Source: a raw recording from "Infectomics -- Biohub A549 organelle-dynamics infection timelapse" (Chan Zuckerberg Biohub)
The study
Live A549 human lung adenocarcinoma cells carrying fluorescent reporters were imaged over time by correlative label-free and light-sheet fluorescence microscopy (Mantis) under three conditions: uninfected, Dengue virus (MOI 5) and Zika virus (MOI 5), with 81 fields each, one well per condition.

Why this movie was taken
It is one of the 81 fields of the Zika well (B4), collected to record cell and organelle dynamics during infection beside the other conditions; it was not chosen for what it shows and may be uneventful. Left panel: fluorescence, green = CAAX-mScarlet (plasma membrane), magenta = H2B-IFP (nucleus). Right panel: label-free phase of the same field, one plane. No channel reports which cells are infected. 11 frames, 120 min apart, from 5 h to 25 h after infection (taking the archive's 'hours post perturbation' as the first frame); 0.260 µm per pixel. Fluorescence is the archive's projection, which may not span the cells' whole depth, shown at gamma 0.7 with fixed contrast; the brightest parts can saturate. Bleaching, drift and focus are not corrected. Fields of one well can overlap, so they are not independent replicates.

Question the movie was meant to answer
Do the shape, membrane, nuclei, number or label-free texture of cells in a Zika-exposed well change between 5 and 25 h, and if so how and when?

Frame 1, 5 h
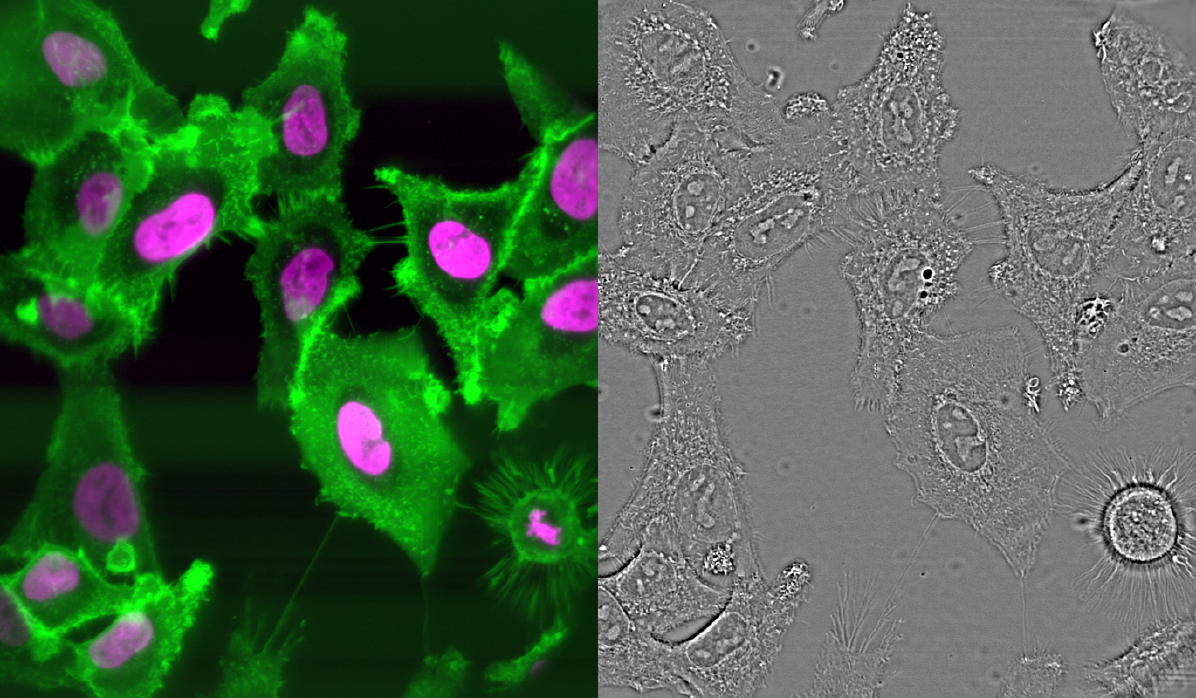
These A549 cells, epithelial cells from a lung adenocarcinoma, grow as a loose, subconfluent sheet, spreading, crawling and dividing. CAAX-mScarlet is anchored by its lipid tail mainly in the plasma membrane, so it brightens where membrane folds or stacks: ruffles, filopodia and cell contacts. H2B-IFP marks chromatin, and the phase image adds nucleoli and cytoplasmic granules. In other work, Zika virus enters by endocytosis and replicates on remodelled ER membranes around the nucleus, with most new virus released roughly a day after entry; paraptosis-like vacuoles or apoptosis can follow. The experiment asks whether such effects reach cell shape, nuclei, number or texture by 25 h.

At 5 h the population looks healthy and proliferating. Most cells are flat and attached, with intact interphase nuclei and clear nucleoli, and fine membrane fibres bridge the gap between two central neighbours. One cell is in mitosis: it has rounded up, its H2B is condensed into an irregular mass, probably prometaphase or metaphase, and retraction fibres still tether it to its former footprint. One central cell carries a few dense perinuclear droplets, possibly lipid, and another has a notched nucleus; such variation is common in this line. H2B level also differs between cells, probably reflecting reporter expression. Nothing here identifies an infected cell.

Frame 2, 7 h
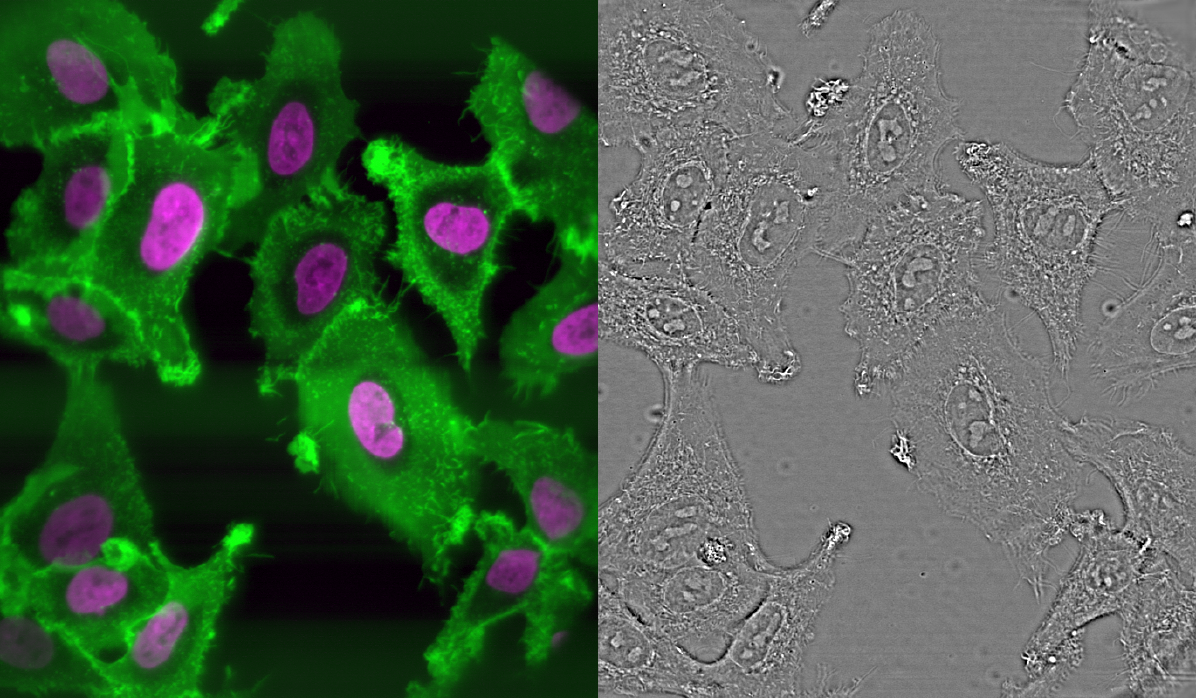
The mitotic cell has probably completed division. Its rounded body and condensed chromatin are gone, and two flattened cells with compact interphase nuclei now lie side by side at or near its site. Division itself fell between frames, and a neighbour could have crawled in, but two hours is enough for anaphase, cytokinesis and respreading.

Elsewhere the cells are remodelling their adhesions as they migrate. The central cell has drawn in its long trailing extension and become more compact, and the straight fibres to its neighbour have given way to short, curved ones. That neighbour has parted from the cell on its far side and concentrates CAAX membrane at a ruffled corner, while a cell to the left has pushed out a ruffle-tipped protrusion, probably by actin-driven extension.

The central cell's dark droplets are no longer visible, perhaps dispersed or outside the single phase plane. Nuclei and nucleoli remain intact, with no evident vacuolation or death, so nothing here points to a viral effect.

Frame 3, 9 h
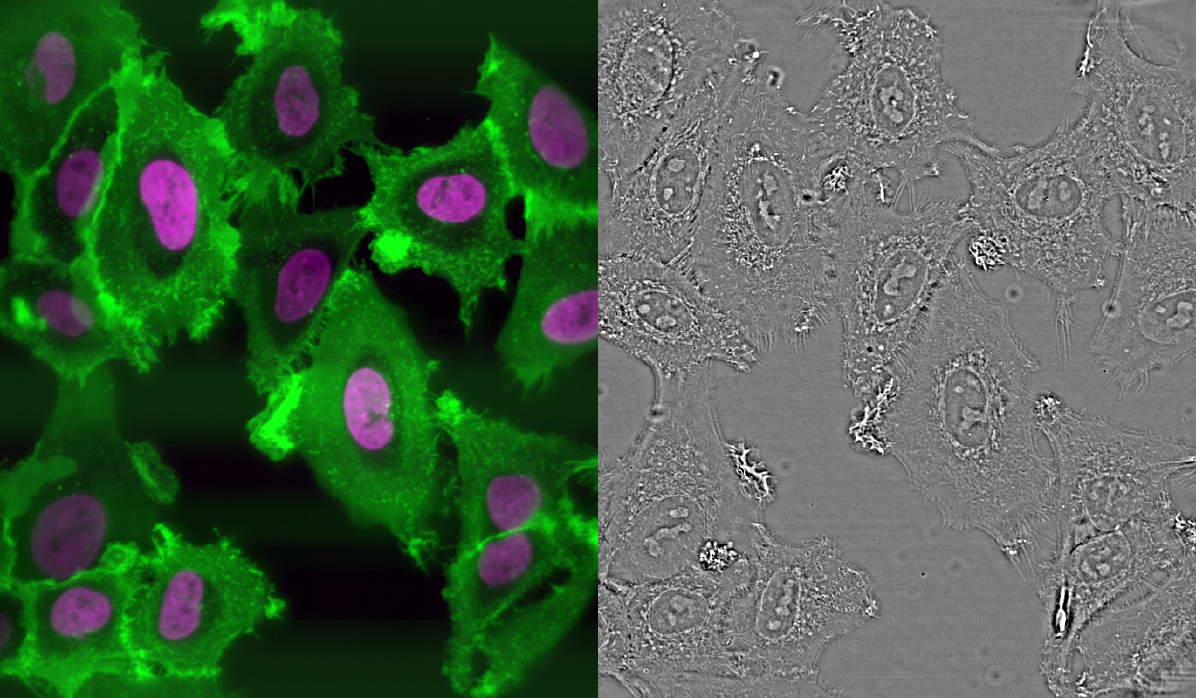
The cells are still exploring and re-forming contacts, and none is visibly dividing or dying. The ruffle-tipped protrusion seen on the left at 7 h has been drawn in, and its cell has become broader. The tapered cell near the centre has also spread into a polygon: its tail has shortened, its main ruffle lies on a different side, and it now reaches toward the dim central cell. This fits a shift in where actin drives protrusion, with old adhesions releasing.

The dim cell and its large neighbour now meet along a ladder of short membrane bridges with gaps between them. These are probably adhesive filopodia or retraction fibres, but two frames cannot show whether the contact is zippering up or pulling apart. Beside it, CAAX membrane has built up into a large folded ruffle.

The large cell's notched nucleus is smoother, perhaps through reshaping or rotation, which argues against progressive fragmentation. Nucleoli remain distinct and no large vacuoles appear, so nothing here singles out infection.

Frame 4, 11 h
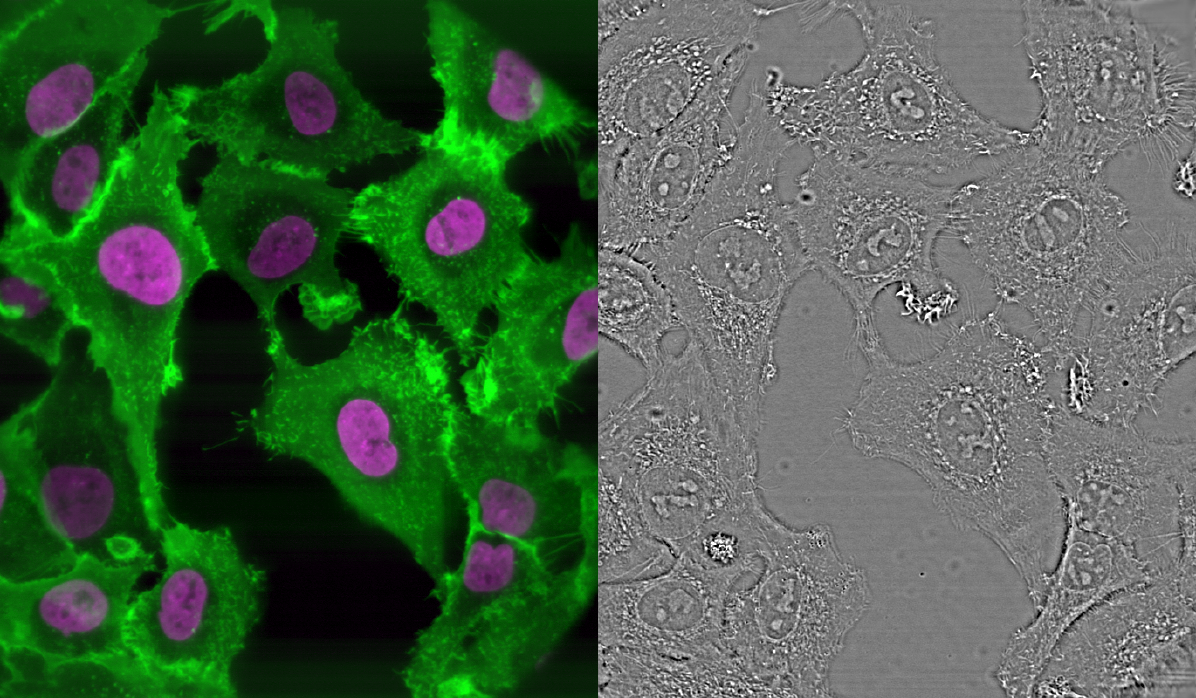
The sheet is exchanging contacts, and the ladder-like junction seen at 9 h has mostly come apart. The dim central cell and its large neighbour are now separated by a gap, joined only by a narrow membrane strand at one end, so most of those bridges were probably pulled out or retracted as the cells moved apart. The dim cell has meanwhile met the polygonal cell beside it through a comb of parallel CAAX-rich filopodia. A folded ruffle now projects from the dim cell's side of the gap, probably its own. The large cell has lost its earlier ruffle, leaving fine fibres at that edge.

To the left, the cell with bright H2B has elongated, sending a long process toward the lower group while its nucleus has become rounder.

The large cell's nuclear notch is clear again, so the smoothing I noted at 9 h was not lasting; one nucleus in the lower-right pair is also indented. Both remain single nuclei, with no evident mitosis, death or large vacuoles. This still looks like ordinary migration.

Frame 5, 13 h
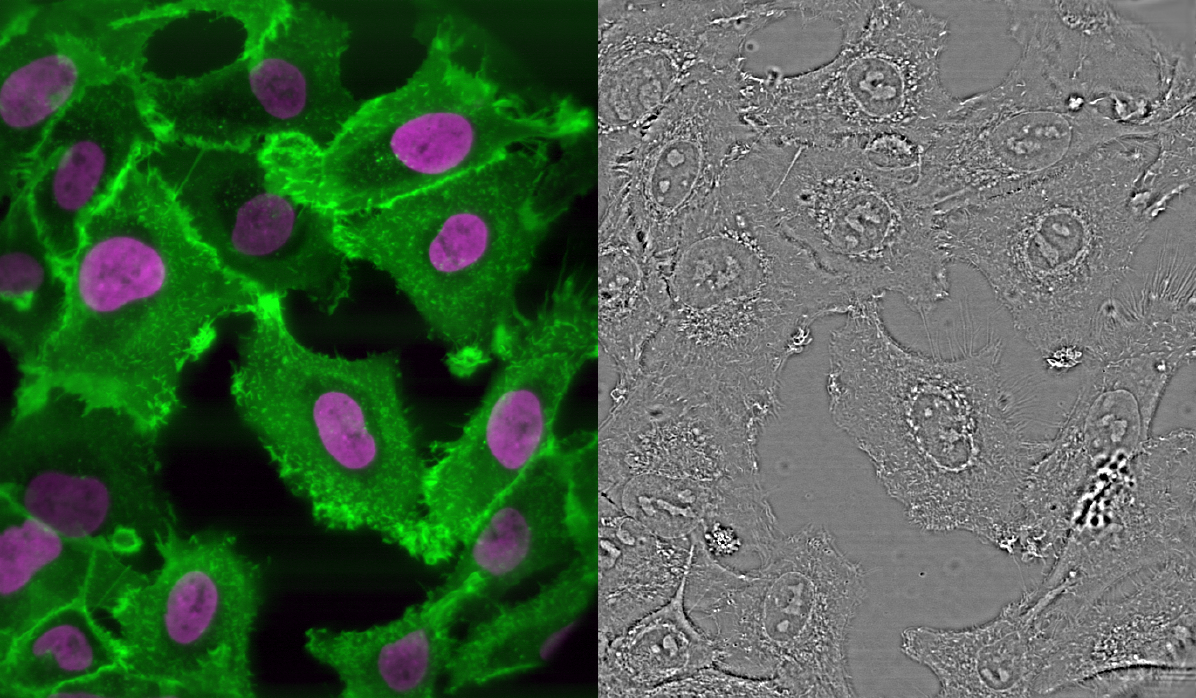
The cells are still migrating and swapping neighbours. A strongly H2B-labelled cell has wedged itself between the top, dim and polygonal cells. It probably arrived from beyond the field: its nucleus is larger (about 300 against 220 µm²) and holds roughly twice the H2B signal of the upper-right cell at 11 h, more than two hours of growth would give. It forms a long CAAX-rich border with the polygonal cell, and its broad ruffled front seems to overlap the dim cell, whose filopodial comb has given way to a shorter, uneven contact.

The large central cell has withdrawn the tail it extended toward the lower-right pair. Its narrow strand is now a thick, CAAX-rich point where it meets the dim and left-hand cells, perhaps an adhesion under tension. The left-hand cell has likewise drawn in its long process and broadened.

In phase, a cluster of dense, dark droplets has appeared among the lower-right cells, whose identities are uncertain after this rearrangement. They could be lipid droplets or vacuoles, but the dim cell's similar droplets at 5 h were transient. Nuclei remain intact, with no visible mitosis or death, so an infection effect is still unproven.

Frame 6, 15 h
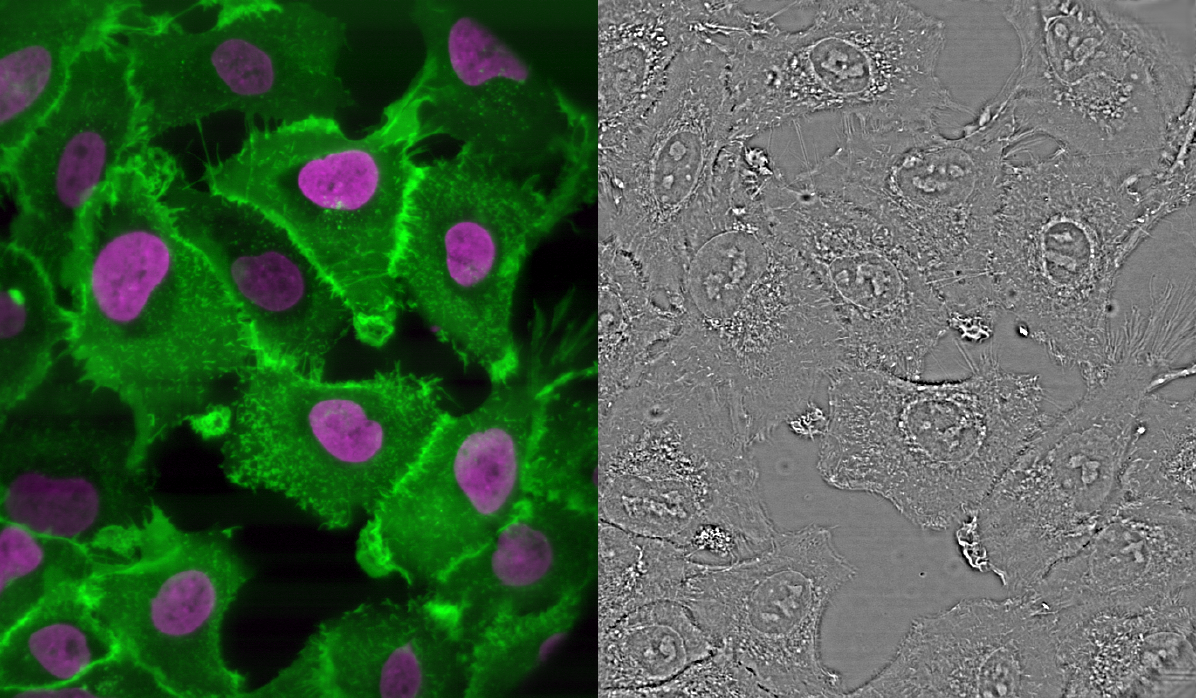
The bright-H2B cell that was wedging in at 13 h has pushed fully between the dim and polygonal cells, separating them. It has turned its front: the broad ruffle over the dim cell is gone, and its body now tapers to a compact, ruffled tip in the gap. Its cluster of CAAX puncta, probably endosomal or Golgi membrane, has moved from one side of the nucleus to the side facing this tip, as expected if the cell repolarised. Fine fringes line its new borders, and fibres span the gap opening behind it toward the top cell.

The central cell has exchanged its narrow CAAX-rich point for a broader contact, and the lower-right neighbour now abuts it along a long border. Its notch persists in a single nucleus.

The dense droplets among the lower-right cells are no longer visible, weakening a progressive vacuolation reading. A tiny H2B-positive fragment lies beside the polygonal cell, of unknown origin; the nuclei in view remain intact.

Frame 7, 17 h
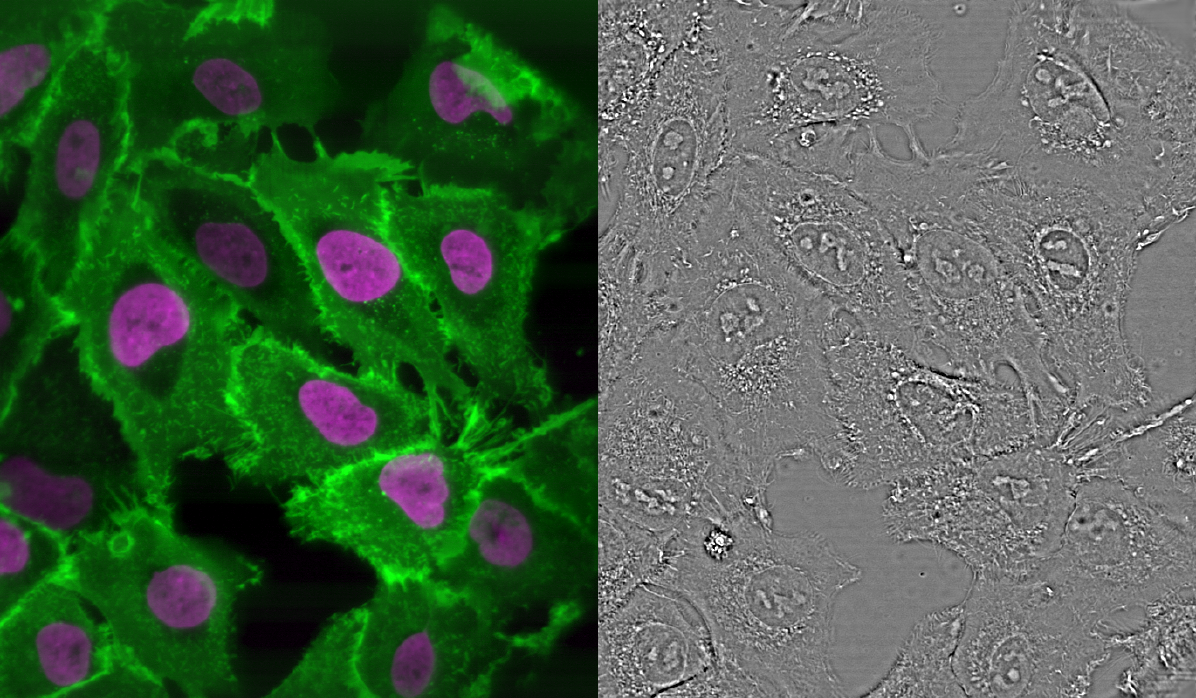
The bright-H2B cell has kept the polarity it adopted by 15 h and driven its body into the gap. Its nucleus has followed, fine CAAX puncta still lie on the leading side, and the compact ruffled tip has broadened into a sheet reaching toward the central cell. Only small openings remain along those borders, so its neighbours are re-forming contacts rather than detaching.

The lower-right neighbour has probably moved beneath the central cell, replacing its side contact with a thick, CAAX-rich border and spreading a fringed front into the open space. Straight fibres near its rear may be retraction fibres, though another cell could own them. The central cell is narrower, perhaps compressed, and its nuclear notch is shallower.

The left-hand nucleus is now indented beside a granule-rich perinuclear zone. The upper-right nucleus is more irregular where bright CAAX membrane overlaps it, so folding or overlap could explain its outline. The small H2B fragment is no longer visible. No mitosis or death appears, and no change can be assigned to infection.

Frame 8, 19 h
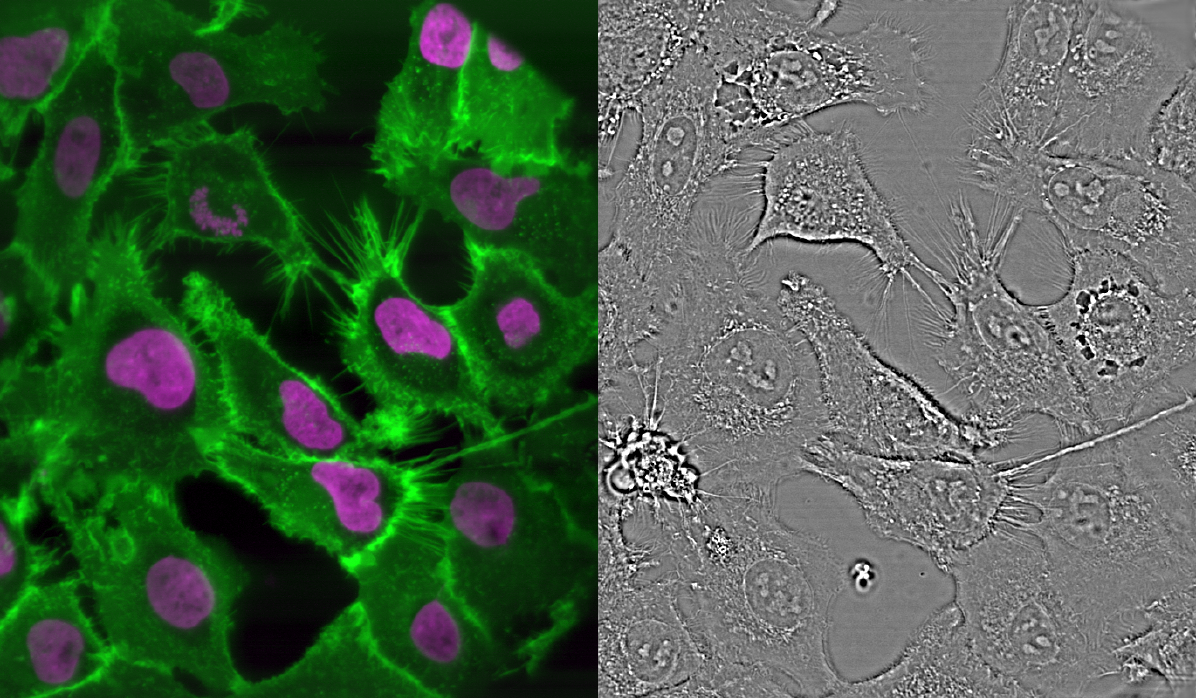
The dim cell has entered mitosis. Its H2B has condensed into a ragged, open arc of chromosomes, its nucleoli are gone, and it has drawn in its body, leaving fine retraction fibres. This is probably prometaphase, before full rounding.

Its retraction does not explain all the new open space. The bright-H2B cell has withdrawn the sheet that reached toward the central cell and bristles with fibres where it touched its neighbours. The central cell has narrowed to a taper, so the contacts re-formed by 17 h did not last.

The polygonal cell has rounded its outline, and dense dark bodies, vacuoles or lipid droplets, ring its nucleus; similar bodies flank the top cell's nucleus. The polygonal cell's nucleus has shrunk in projection from about 195 to 126 µm², but the bright-H2B cell's also fell, from about 350 to 250 µm², without such bodies, so cell retraction explains the shrinkage better than vacuolation does.

At the left edge, a cell has probably died. A blebbed, high-contrast mass stands where a dim intact nucleus of about 280 µm² lay at 17 h; only a few small H2B specks remain there, and fibres span newly open space beside it. Fragmented chromatin and blebbing suggest apoptosis, though chromatin outside the projection could hide an intact nucleus. The timing fits a Zika effect, but sporadic death or stress could look the same.

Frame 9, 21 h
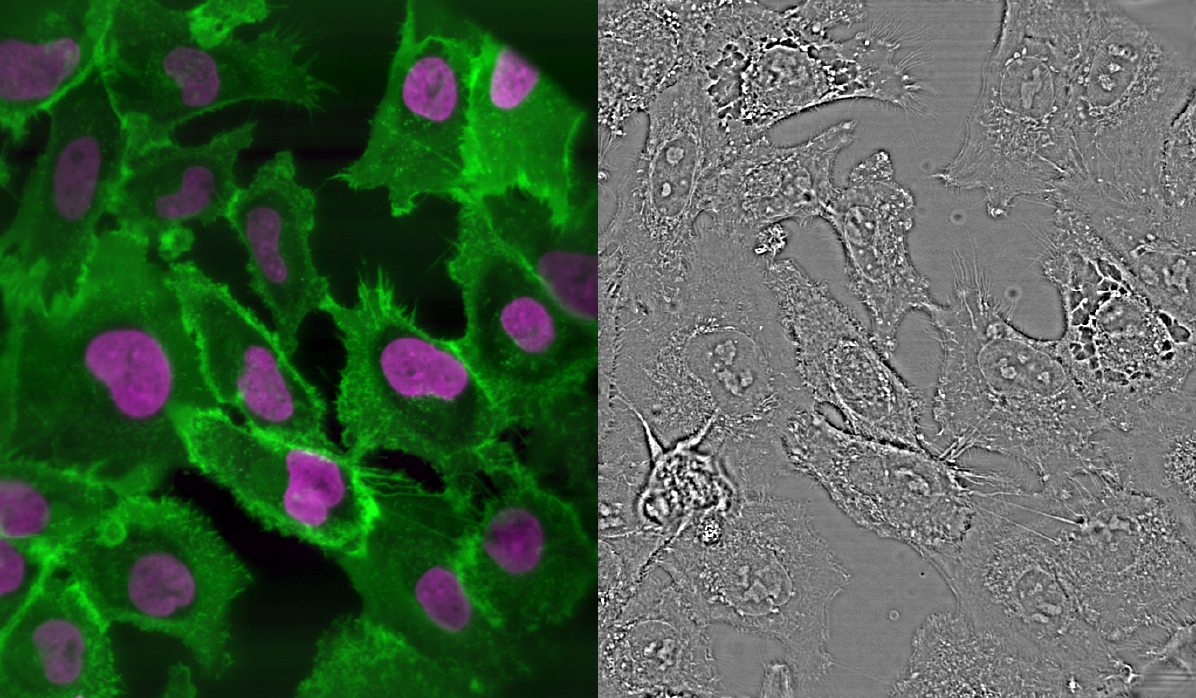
The dim cell has divided. Two smaller cells with similarly faint H2B now sit side by side where it stood, already flattened and with short ruffled edges, which confirms the prometaphase reading at 19 h. Their nuclei are curved and narrow, as expected of chromatin that decondensed recently from two plates. Anaphase and cytokinesis fell between frames.

The polygonal and top cells have kept their dense perinuclear bodies, which now form larger, angular, dark-rimmed clusters. Unlike the earlier transient droplets, these persist, so progressive vacuolation or lipid accumulation is more plausible. The polygonal cell's nucleus has regained part of its projected area (126 to about 163 µm²) and the cell has spread again, arguing against imminent death. Zika-induced vacuoles would fit, but so would other stress.

The high-contrast mass on the left has shifted inward and bears thick tapering processes. The dim nucleus has not reappeared; only the faintest H2B speck remains, and a neighbour with brighter H2B has moved into the vacated edge. This still favours a dead or dying cell whose remains lie on the sheet, although the processes leave open a living, poorly labelled cell.

The bright-H2B cell has respread, losing many of its fibres.

